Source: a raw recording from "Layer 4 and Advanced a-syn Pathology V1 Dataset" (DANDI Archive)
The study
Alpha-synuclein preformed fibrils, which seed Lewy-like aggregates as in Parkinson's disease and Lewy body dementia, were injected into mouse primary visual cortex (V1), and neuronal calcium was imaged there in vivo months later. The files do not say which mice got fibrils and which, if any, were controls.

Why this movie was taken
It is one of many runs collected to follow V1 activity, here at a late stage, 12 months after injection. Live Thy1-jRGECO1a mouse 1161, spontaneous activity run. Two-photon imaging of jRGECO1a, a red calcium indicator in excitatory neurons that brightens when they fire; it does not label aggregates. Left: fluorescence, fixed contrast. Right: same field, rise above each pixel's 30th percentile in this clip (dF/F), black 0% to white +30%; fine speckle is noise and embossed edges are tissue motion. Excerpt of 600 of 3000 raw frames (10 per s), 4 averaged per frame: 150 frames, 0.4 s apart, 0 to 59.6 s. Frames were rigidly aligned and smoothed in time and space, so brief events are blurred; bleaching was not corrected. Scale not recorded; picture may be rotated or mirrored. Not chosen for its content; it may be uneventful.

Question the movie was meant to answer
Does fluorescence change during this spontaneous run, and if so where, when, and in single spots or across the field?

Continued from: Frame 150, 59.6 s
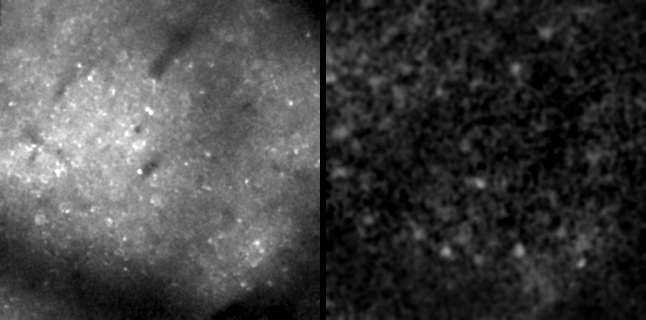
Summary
Excitatory neurons in V1 admit calcium when they fire, and jRGECO1a brightens until the calcium is cleared. Diffuse neuropil pools many dendrites and axons, while compact sources are probably single somata or thick dendrites. Over the minute, this network alternated between lows and shared rises spanning about -8% to +10% of baseline. Rises peaked near 1.6, 8.4, 10.8, 12.4, 20.0, 23.2, 28.0, 33.2, 39.6, 44.8, 48.0, 50.8, 54.4 and 58.0 to 58.4 s, the largest at 10.8 s. The deepest lows came at 4.4, 6.4, 18.4, 21.2, 35.6 and 46.0 s. Through them the fixed bright puncta, which respond less to calcium (PMC4846379), kept their contrast, so changing neuropil calcium explains the swings better than depth shifts.

Individual sources kept separate timing throughout. The central-vessel body burst at 12.0 to 12.8 s and again near 29.6 s. Near the dim margin, one soma fired at 25.6 s and, to about 70%, at 29.2 to 29.6 s; a neighbour fired between those bouts, at 27.6 s, and again at 44.0 and 55.2 s. Upper-field and far-side cells exceeded +30% between 29.6 and 34.0 s. At 59.6 s the neuropil was still about 4% raised and a few sources remained active.

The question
Largely answered. Fluorescence changes both in single spots and across the field. The spots are the firmest evidence of firing: the central-vessel body at 12.0 to 12.8 s, the margin somata at 25.6 to 30.8 s and the upper near-side cells at 32.0 to 34.0 s rose strongly and locally, and some fire while the field is low, as at 35.2 s. The field-wide swings are weaker, touch nearly all the tissue, and are usually stronger toward the lower field, either at the far-side cluster (48.0 s) or nearer the middle (20.0 s). They are probably mostly shared neuropil calcium. In V1, neuropil is known to vary coherently over at least 200 micrometres (PMC5519560). A small axial shift cannot be excluded without a calcium-insensitive marker. Another run of this mouse and a run of a different mouse show swings of similar size, so they are not peculiar to this run. The movie cannot address alpha-synuclein, because fibril status is unknown.

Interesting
1. Two neighbouring somata near the dim margin fired in alternation (25.6, 27.6, 29.6 s), and both fired again later, one at 44.0 and 55.2 s and the other, more weakly, at 47.6 s. They could share input or form a local ensemble, or be independent cells close together by chance. Confidence is high for separate, repeated firing, low for an ensemble. Test: extract traces from all 3000 frames and compare sequences with time-shuffled data.

2. The lower far-side punctate cluster was the strongest region in several rises (10.8, 48.0, 50.8, 58.0 s) and rose almost alone at 15.2 to 15.6 s, but not in those at 8.4 and 20.0 s, which favoured tissue nearer the middle. Different inputs may recruit different regions. Confidence is moderate for regional differences, low on cause. Test: map the rises over the whole run and ask whether the same few patterns recur.

3. Shared lows and rises change the diffuse felt but not the puncta within it. Waves of synaptic input and firing, perhaps set by arousal, would do this; light from out-of-focus tissue could contribute. Confidence is moderate for a neural origin, low on what drives it. Test: record running and pupil size together with a calcium-insensitive marker and axial position.

